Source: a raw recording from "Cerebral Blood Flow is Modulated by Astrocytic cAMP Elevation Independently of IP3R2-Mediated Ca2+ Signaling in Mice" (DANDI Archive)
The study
Astrocytes wrap the brain's blood vessels. The authors ask whether raising astrocyte cAMP changes vessel diameter, and whether this needs calcium release through the IP3 receptor IP3R2. In the test mice, astrocytes carry bPAC, a bacterial enzyme that makes cAMP under blue light.

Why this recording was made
It is one of many, not selected for what it shows, and belongs to the control group compared with bPAC mice. A female C57BL/6j mouse, 11 weeks old, under ketamine-xylazine, is imaged from above over somatosensory cortex with a one-photon macroscope. Astrocytes express Pink Flamindo, which brightens as cAMP rises; vessels are dark and single cells are not resolved. Left: fluorescence, fixed contrast. Right: smoothed brightness change from the first 18 s (mid-grey none, white up, black down, ±12%). Blue light is on from 18.9 to 21.9 s; an even flash then is light leaking into the camera. The clip is an excerpt of 0 to 119.2 s, 150 frames about 0.8 s apart, each averaging 4 raw frames. Scale not recorded. Bleaching and motion are uncorrected; blood volume, movement and bleaching also alter brightness.

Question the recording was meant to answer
In a control mouse, does the astrocyte cAMP signal change after a 3 s blue-light pulse, and if so when and where?

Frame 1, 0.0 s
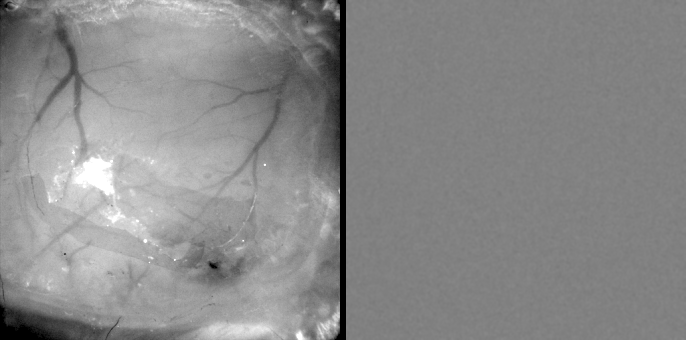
Astrocytes tile this patch of somatosensory cortex, and their endfeet wrap the vessels that supply it. In these cells, receptors coupled to Gs, such as β-adrenergic receptors, drive adenylyl cyclases to make cAMP, while phosphodiesterases break it down, so resting cAMP reflects a balance between the two. Ketamine-xylazine probably holds the noradrenaline drive low, because xylazine suppresses locus coeruleus firing. Pink Flamindo reports the pooled cAMP of many astrocytes here, and pial vessels branch across them as dark trees because haemoglobin absorbs the light.

The experiment is about to ask whether 3 s of blue light alone alters that balance. As a control, this mouse should lack the light-driven cyclase bPAC, so any later change would have to come from the animal's own signalling, from blood absorbing more or less light, or from the sensor's response to light.

At this moment astrocyte cAMP appears to be at rest: the change map is nearly uniform, with no region or vessel territory standing out from the pre-light average. The very bright patch at the end of one large vessel marks static fluorescence, perhaps dense expression or damaged, autofluorescent tissue; brightness alone does not mean high cAMP there.

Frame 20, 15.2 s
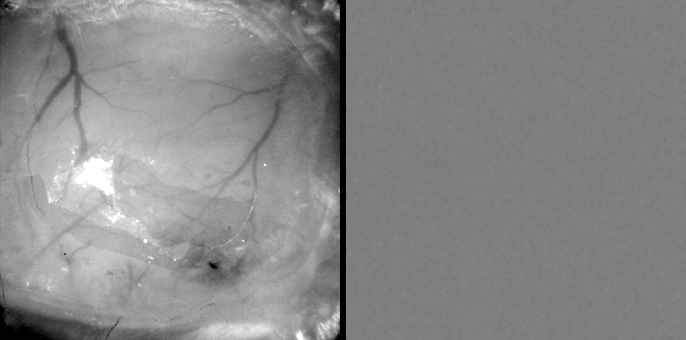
Astrocyte cAMP holds steady through these 15 s before the light, as far as the pooled Pink Flamindo signal can tell. No patch of cortex or vessel territory brightens or darkens beyond the fine noise, so synthesis and breakdown probably stay matched across the population. The map does drift very slightly and evenly darker, by a percent or less; bleaching of the sensor explains this more simply than every astrocyte losing cAMP at once.

The pial vessels keep their visible calibre and the map shows no vessel-shaped bands, so there is no sign of a large change in blood volume or of tissue movement. Small or opposing changes in single astrocytes would be averaged away here. Because the reference average includes this same period, flatness shows that cAMP is stable, not that it is low, so my earlier "at rest" should be read that way.

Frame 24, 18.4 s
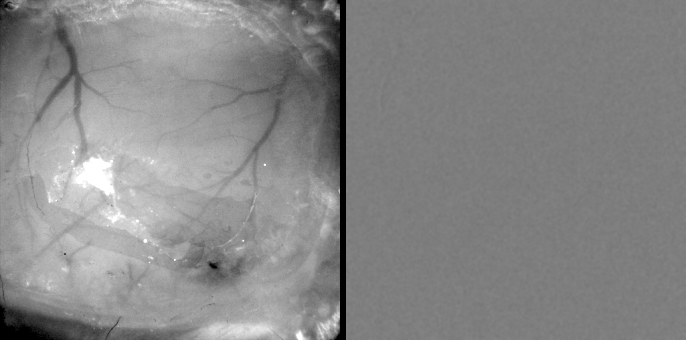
Astrocyte cAMP is still steady in this last frame before the blue light. Across these 3 s the pooled Pink Flamindo signal slips by only about 0.1%, alike in the open cortex and along the large vessels, which continues the slow even drift. The animal's own signalling therefore gives no visible sign of a spontaneous cAMP surge, such as a burst of noradrenaline might cause, that could be mistaken for a response to light.

A very faint, thin line now shows beside the large branching vessel. It follows a small, pale vessel running next to the trunk, and its pattern of a light edge beside a dark one means that this vessel has crept sideways toward the trunk, by a small fraction of its own width, during the baseline. The large vessels and the cortex do not shift with it, so this is local movement of one vessel rather than a shift of the tissue, and it began before any blue light. A later brightening or darkening of the astrocytes would thus start from a stable baseline, although slow drift, probably bleaching, could continue underneath it.

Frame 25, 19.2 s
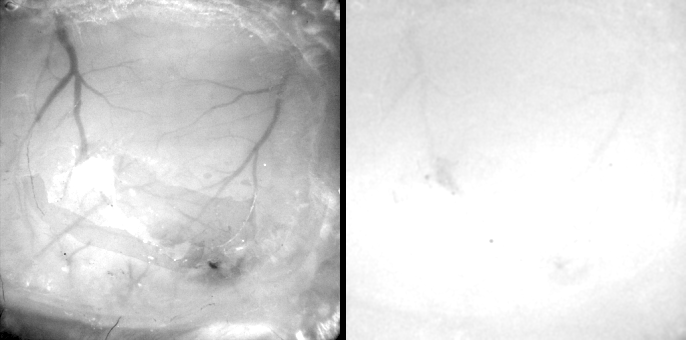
The blue light is now on, and for the moment it hides the astrocytes' cAMP. The Pink Flamindo channel jumps everywhere, by about 11% on average and beyond the map's 12% limit in places, within a single frame step. Light leaking into the camera explains this best, because the jump is abrupt and this mouse is expected to lack bPAC. Speed alone would not rule out cAMP: in bPAC mice recorded the same way, the signal can climb by 10% or more within a second or two of light. Astrocytes relying on their own receptors are slower; in mouse cortex, noradrenergic axons had to be driven for 10 s or longer before Pink Flamindo rose (PMC6981284).

The gain is strongest over the central and lower part of the window, probably reflecting where the blue beam falls rather than a region of more responsive astrocytes. The large vessels gain slightly less than the cortex around them, as expected if haemoglobin absorbs blue light; their calibre shows no visible change, so this is not evidence of dilation. The very bright patch also gains relatively little, as expected when a similar amount of light is added to a high baseline. Any real cAMP response must be judged after the light goes off.

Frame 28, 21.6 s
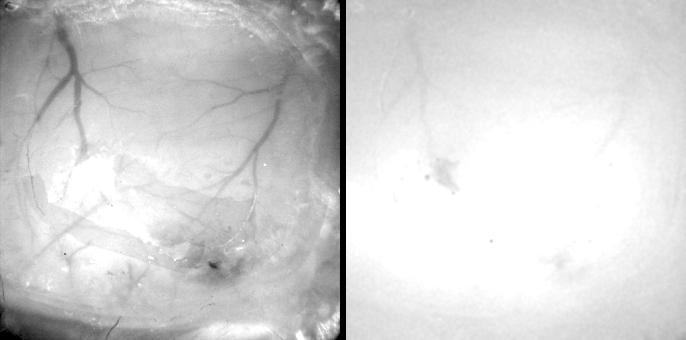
Astrocyte cAMP stays hidden while the blue light is on, so these 2.4 s cannot show whether the cells respond. The Pink Flamindo channel gains further at 20.0 and 20.8 s, then falls back at 21.6 s to near or below its level at 19.2 s. That rise and fall tracks the light pulse. The first and last averages probably catch only part of it, so the late drop should not be read as phosphodiesterases clearing cAMP.

The gain remains one smooth, broad field over the central cortex, ignoring vessel territories, as expected of a light beam. Its shape differs between the first and last frames, so the lower emphasis I noted at 19.2 s may partly reflect incomplete exposure rather than beam position alone.

The pial vessels keep their visible calibre and still gain slightly less than the surrounding cortex, so there is no sign of dilation. A small cAMP change could be buried under this leak.

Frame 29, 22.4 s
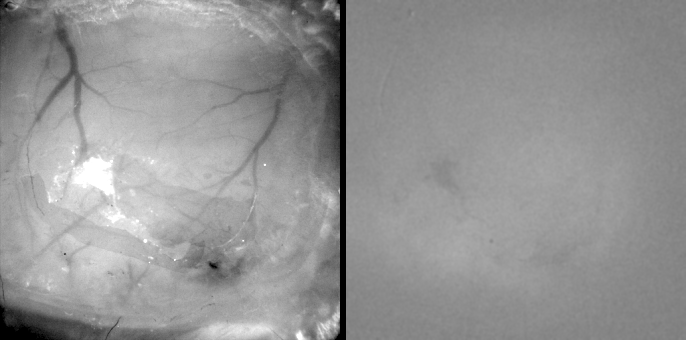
With the blue light off, the astrocytes' own signal can be read again, and Pink Flamindo drops within one frame step from about 11% to a small excess, about 2-3% over the central and lower cortex and about 0.5% at the edges. A fall this fast fits the leak ending; phosphodiesterases could hardly clear a cortex-wide cAMP load in under a second.

The remaining excess is not yet evidence of a cAMP rise. It is centred where the blue light was strongest, but is more concentrated there than the leak was, so it is not simply a weaker copy of the leak caught at the tail of the pulse. That favours a brief brightening of the sensor itself by blue light, as shown for the mApple-based calcium indicator R-GECO1 (PMC3586699). If astrocytes were really making more cAMP, the excess should hold or grow over the next seconds; a light-altered sensor should relax instead.

The pial vessels keep their calibre and barely mark the map, so no dilation is evident. The very bright patch gains less than its neighbours, as expected if much of its light is static fluorescence rather than sensor.

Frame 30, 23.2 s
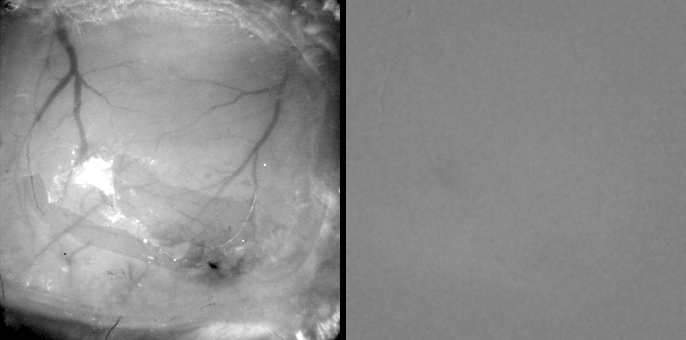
The astrocytes show no sign of a sustained cAMP rise just after the light. The Pink Flamindo excess shrinks from about 2-3% to roughly 1% over the central and lower cortex in one frame step, instead of holding or growing as continued cAMP synthesis would make it. Breakdown by phosphodiesterases is an unlikely cause, because the loss is so fast.

What remains is faint but still follows the blue light, strongest over the central and lower cortex and only about 0.2-0.4% toward the edges, with the very bright patch still gaining slightly less than its surroundings. Leak should be gone by now. A trace that keeps the beam's pattern and loses about 70% of its size in 0.8 s fits better with blue light having briefly brightened the mApple-based sensor itself; the related R-GECO1 relaxes over a similar 0.6-1 s (PMC3586699). A very small cAMP change cannot be excluded.

The pial vessels keep their visible calibre and leave no clear vessel-shaped bands, so no dilation or large blood-volume change is evident. A slower response, through the animal's own receptors, could still appear later.

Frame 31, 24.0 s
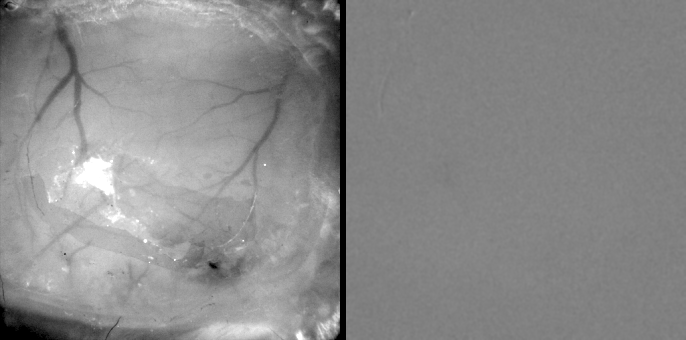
Astrocyte cAMP looks close to its pre-light level about 2 s after the blue light ended, with no rise emerging from the population. The Pink Flamindo excess shrinks again, to about half a percent over the central and lower cortex and 0.2% or so at the edges, so it still fades in the pattern of the blue beam. The steps down keep getting smaller, by a similar fraction each time, which resembles a light-altered sensor relaxing with a time constant near 0.7 s. Had the light started sustained cAMP synthesis, the signal should be holding or climbing by now. Fast clearance of a small cAMP pulse by phosphodiesterases cannot be ruled out, but the immediate, simple decay makes that less likely.

The very bright patch remains marginally below its surroundings, consistent with static fluorescence that did not share the gain. The line along the small vessel beside the trunk is visible again, so that vessel is still displaced slightly toward the trunk, while the large vessels and the cortex have not moved and their calibre shows no visible change. Slower noradrenergic or vascular responses remain to be tested.

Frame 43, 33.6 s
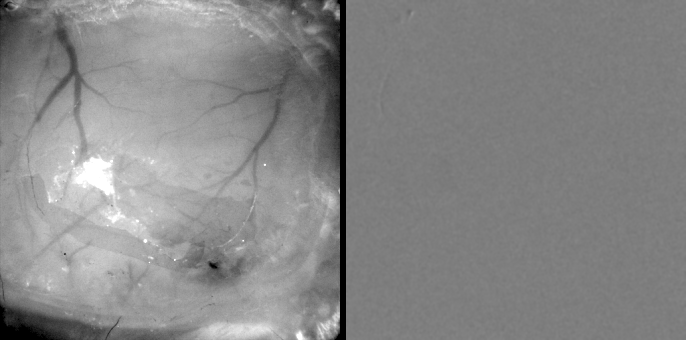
Astrocyte cAMP shows no build-up through almost 12 s after the blue light, so the pulse has not set off any slow accumulation that this pooled signal can detect. Pink Flamindo stops falling at about 24.8 s and stays level until about 32 s, then by 33.6 s slips back to the level it had just before the light. A few tenths of a percent therefore seem to linger above the earlier downward drift for some 8-10 s. That remainder is barely larger than the slow wander of the signal; a slower part of the light's effect on the sensor is the simplest guess, but a very small cAMP rise would look similar.

This interval is informative because bPAC's activity decays with a time constant of about 10 s after light ends (PMC8522238), so astrocytes carrying it would still be making cAMP now. The signal fits a mouse without that cyclase, and gives no sign of a clear noradrenaline-driven rise either.

The large pial vessels keep their visible calibre, so no delayed dilation is evident. The small vessel beside the trunk stays displaced by a steady, slight amount, and the very bright patch stays about 0.2% below its surroundings. Small changes in a few astrocytes would remain hidden.

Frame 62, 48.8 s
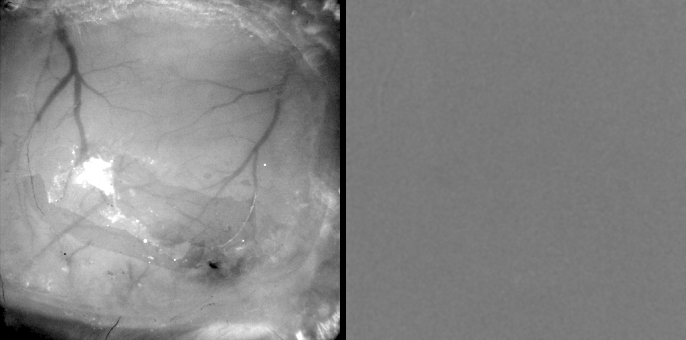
Astrocyte cAMP still shows no response, now about 27 s after the blue light ended. Pink Flamindo only slips further below its pre-light level, by about 0.3% over these 15 s, across open cortex and vessel territories alike. Continued bleaching explains this most simply, although a slight, cortex-wide fall in cAMP or a small rise in blood absorption could look similar. A slow rise no larger than this drift could also be cancelled by it.

The longer wait weakens the case for a delayed response through the animal's own receptors, such as noradrenaline acting through Gs. The large pial vessels keep their visible calibre. The small vessel beside the trunk creeps further sideways, reaching about a tenth of its own width near 38-41 s, and comes most of the way back by 46-49 s. Its larger neighbours and the cortex stay still, so this is a reversible movement of that one vessel, perhaps from a change in its pressure or tone or from slight mechanical loading, rather than a shift of the tissue or local cAMP signalling. The very bright patch stays about 0.2% below its surroundings.

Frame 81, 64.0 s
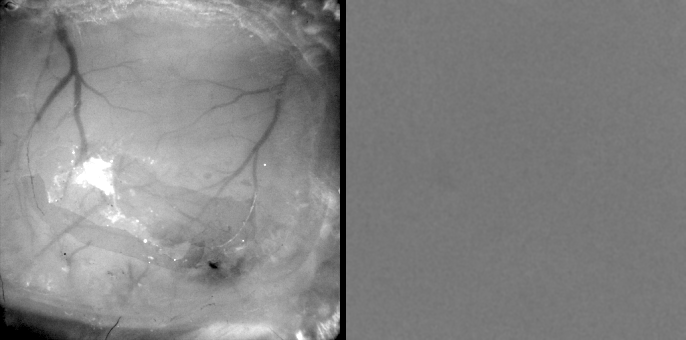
Astrocyte cAMP still shows no response about 42 s after the blue light ended, so synthesis and breakdown probably remain matched across the population. Pink Flamindo slips only marginally further below its pre-light level over these 15 s, by about 0.2%, and almost evenly. That slow decline continues the drift already attributed to bleaching, though a very small cortex-wide fall in cAMP would look the same.

The very bright patch keeps its faint dip of about 0.2% relative to the tissue around it. It neither deepens nor spreads in this interval, although noise makes it easier to see in some frames, such as 64.0 s. A brighter area loses a larger share of its recorded light when sensor or autofluorescent material bleaches over a fixed background, so this fits bleaching better than nearby astrocytes losing cAMP.

The pial vessels keep their visible calibre. The small vessel beside the trunk has moved nearly back to where it started, its line almost gone, so no delayed dilation is evident.

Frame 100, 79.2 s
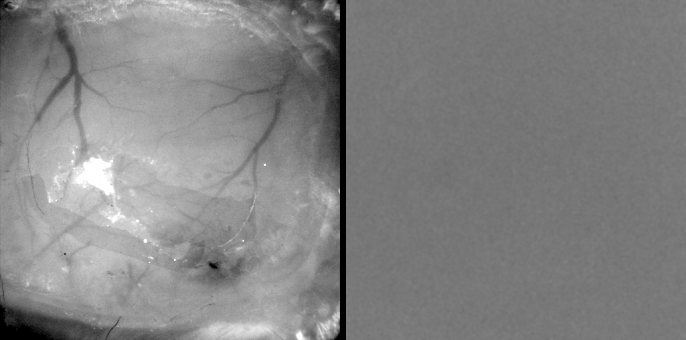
Astrocyte cAMP still shows no detectable response about 57 s after the blue light ended. Pink Flamindo keeps drifting down to about 1% below its pre-light level near 74 s, then steps up by about 0.2-0.3% at 76 s and has lost only part of that gain by 79.2 s. The step is nearly equal over open cortex, vessels and the margins of the window, within about a second, so a small change in the imaging light explains it better than astrocytes making cAMP together. It also hides the downward drift across this interval.

The faint dip over the very bright patch stays near 0.2-0.3% without clearly deepening, so it still fits a property of that bright tissue rather than a cAMP change. By 79.2 s a barely visible light band follows parts of the large branching vessel. Bleaching would do this, because tissue under the blood-filled vessel contributes less sensor light to lose; slightly less blood there would look similar. The large vessels' visible calibre does not change, so a late vascular response is not evident.

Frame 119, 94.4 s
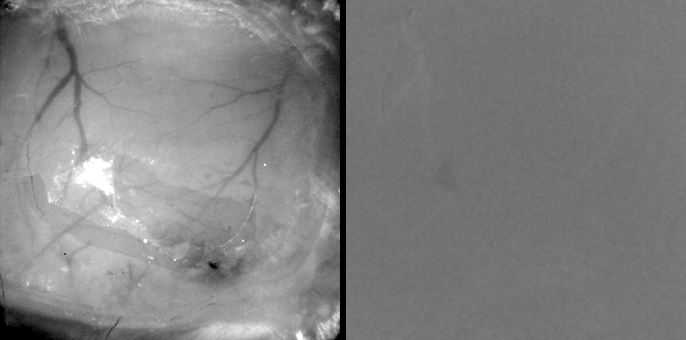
Astrocyte cAMP still shows no detectable response about 72 s after the blue light ended. Pink Flamindo stays almost even across open cortex, slipping by about 0.3% over these 15 s, in line with the slow drift attributed to bleaching.

The dip over the very bright patch deepens from about 0.3% to 0.5% relative to its surroundings, and the light band over the large branching vessel strengthens gradually from 0.2-0.3% to about 0.4%. The bright patch dimming most and the dark vessels least is what bleaching over a fixed background would produce, so neither needs a local change in astrocyte cAMP. Both change fastest near the end of the interval, though, so a slight focus change or a little less blood in the vessel may add to it.

The small vessel beside the trunk starts moving sideways again just before 94.4 s, and its paired light and dark edges return. The large vessels do not shift with it, and their visible calibre does not change, so narrowing is not established.

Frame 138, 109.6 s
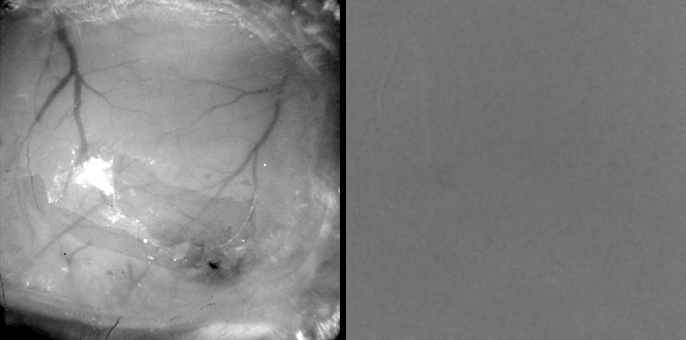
Astrocyte cAMP still shows no detectable response about 88 s after the blue light ended. Pink Flamindo stays almost even across open cortex, and no change builds beyond the slow drift attributed to bleaching, so neither delayed cAMP synthesis nor a spontaneous noradrenergic surge is apparent.

The small vessel beside the trunk stays displaced sideways from 96.8 to 109.6 s, with a light edge against a darker one, again by about a tenth of its own width. It already moved like this near 40 s and returned, so the vessel seems to wander slowly back and forth rather than answer the light pulse. The light band over the large branching vessel and its descending branch holds steady at about 0.4%. Its size is close to what bleaching predicts for a vessel that is darker than the cortex around it, though slightly less blood there, or slight narrowing, cannot be excluded. The large vessels' visible calibre does not change, and neither feature spreads into the surrounding astrocytes.

The dip over the very bright patch also holds near 0.5% without deepening. It remains confined to that unusual tissue, so bleaching or a small focus change is still likelier than a fall in cAMP.

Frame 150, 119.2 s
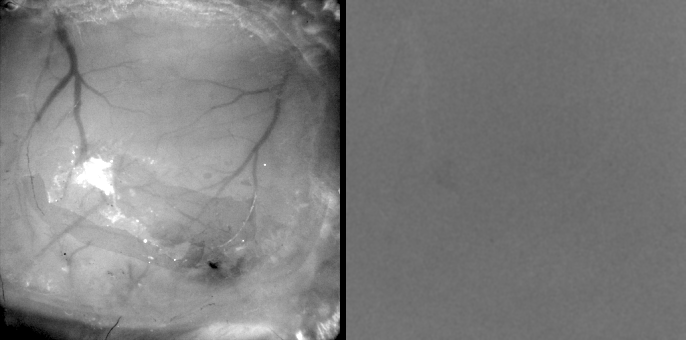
Astrocyte cAMP ends the recording without a detectable response, about 97 s after the blue light went off. Pink Flamindo remains almost even across open cortex, about 1.5-1.8% below its pre-light average, a deficit attributed to bleaching. In this control mouse, the light produced the flash and a trace that faded within seconds, but no sustained cAMP rise anywhere. One recording cannot exclude changes smaller than the drift or confined to a few astrocytes.

The line along the small vessel beside the trunk weakens by 117.6 to 119.2 s as that vessel moves part of the way back, another reversible excursion. The faint light band along the large vessel's trunk and descending branch outlasts it, so the two have different causes. Across the window, dimming is proportional to brightness above a fixed background, so bleaching alone would leave dark vessels relatively light and the very bright patch relatively dark, by about the amounts seen. Slightly less blood remains possible; the trunk's width stays within about 2% of its starting value. Neither feature spreads into the astrocytes around it, so neither suggests a local change in cAMP.

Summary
Cortical astrocytes set their cAMP by balancing adenylyl cyclases, driven by Gs-coupled receptors, against phosphodiesterases; Pink Flamindo reports the pooled result. From 0 to 18.4 s that balance looked stable, with only a slight, even decline of about 0.3%. From 19.2 to 21.6 s blue light leaking into the camera hid the astrocytes' signal. Over the central and lower cortex the excess fell to about 2-3% at 22.4 s, about 1% at 23.2 s and about half a percent at 24.0 s, a decay with a time constant near 0.7 s that kept the pattern of the blue beam; a light-altered sensor explains this better than cAMP. A remainder of a few tenths of a percent may have lasted until about 32 s. After that no sustained rise appeared through 119.2 s, so synthesis and breakdown probably stayed matched. Pink Flamindo drifted down steadily to about 1.5-1.8% below its starting average. The drift began before the light and was proportional to brightness, so bleaching is the likeliest cause, although slowly falling cAMP or rising blood absorption could contribute. A brief step up of 0.2-0.3% near 76 s covered the window's margins as well as the cortex, so it was probably the imaging light. The large pial vessels showed no clear calibre change.

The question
No: in this control mouse, astrocyte cAMP shows no detectable change attributable to the blue pulse, at any time or place. The movie answers this clearly for a large, sustained response, but only partly for a small or brief one. Frames from 19.2 to 21.6 s cannot be used because of the leak, and 22.4-24.0 s hold a fading trace that is probably the sensor's own response to light. From 24.8 s the signal lies within about 0.1% of the pre-light average for several seconds and then only declines, apart from small fluctuations. By contrast, two bPAC mice recorded the same way, with shorter pulses of 0.2 and 1 s, sat about 5% and 18% above baseline a few seconds after the light and took tens of seconds to return. A change of a few tenths of a percent, one slow enough to hide in the drift, or one limited to a few astrocytes could be missed.

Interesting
1. Pink Flamindo stays brighter for about two seconds after the light, most where the blue light was strongest. The trace is not a scaled copy of the leak, a second control mouse shows a similar one after 3 s of light, and its decay resembles that of blue-activated R-GECO1, another mApple-based sensor (PMC3586699). In cultured cells, blue light alone raised Pink Flamindo little (PMC5544736), which fits a small effect. Confidence is moderate that the sensor itself is responsible, and low about the slower remainder of a few tenths of a percent lasting to about 32 s, which a tiny cAMP rise could also produce. Test a cAMP-insensitive version, with exact light timing and faster frames.

2. A small vessel beside the large trunk moves sideways by up to about a tenth of its own width, out by about 40 s, back by 70-90 s, out again from about 94 s, while the large vessels stay still. It began moving before the light, so light is not needed to start it. A change in its pressure or tone, or slight mechanical loading, could move it. Confidence is high that it moves, low about why. Record without blue light and measure its diameter and flow at higher magnification.

3. The large vessels become relatively lighter and the very bright patch relatively darker late on, by about 0.4-0.5%. Bleaching over a fixed background predicts both, at about these sizes; confidence is moderate. Some of the change came between 80 and 97 s, so slightly less blood or a small focus change may add to it. Add reflectance imaging at a haemoglobin-absorbing wavelength, and test the patch with a second emission band.

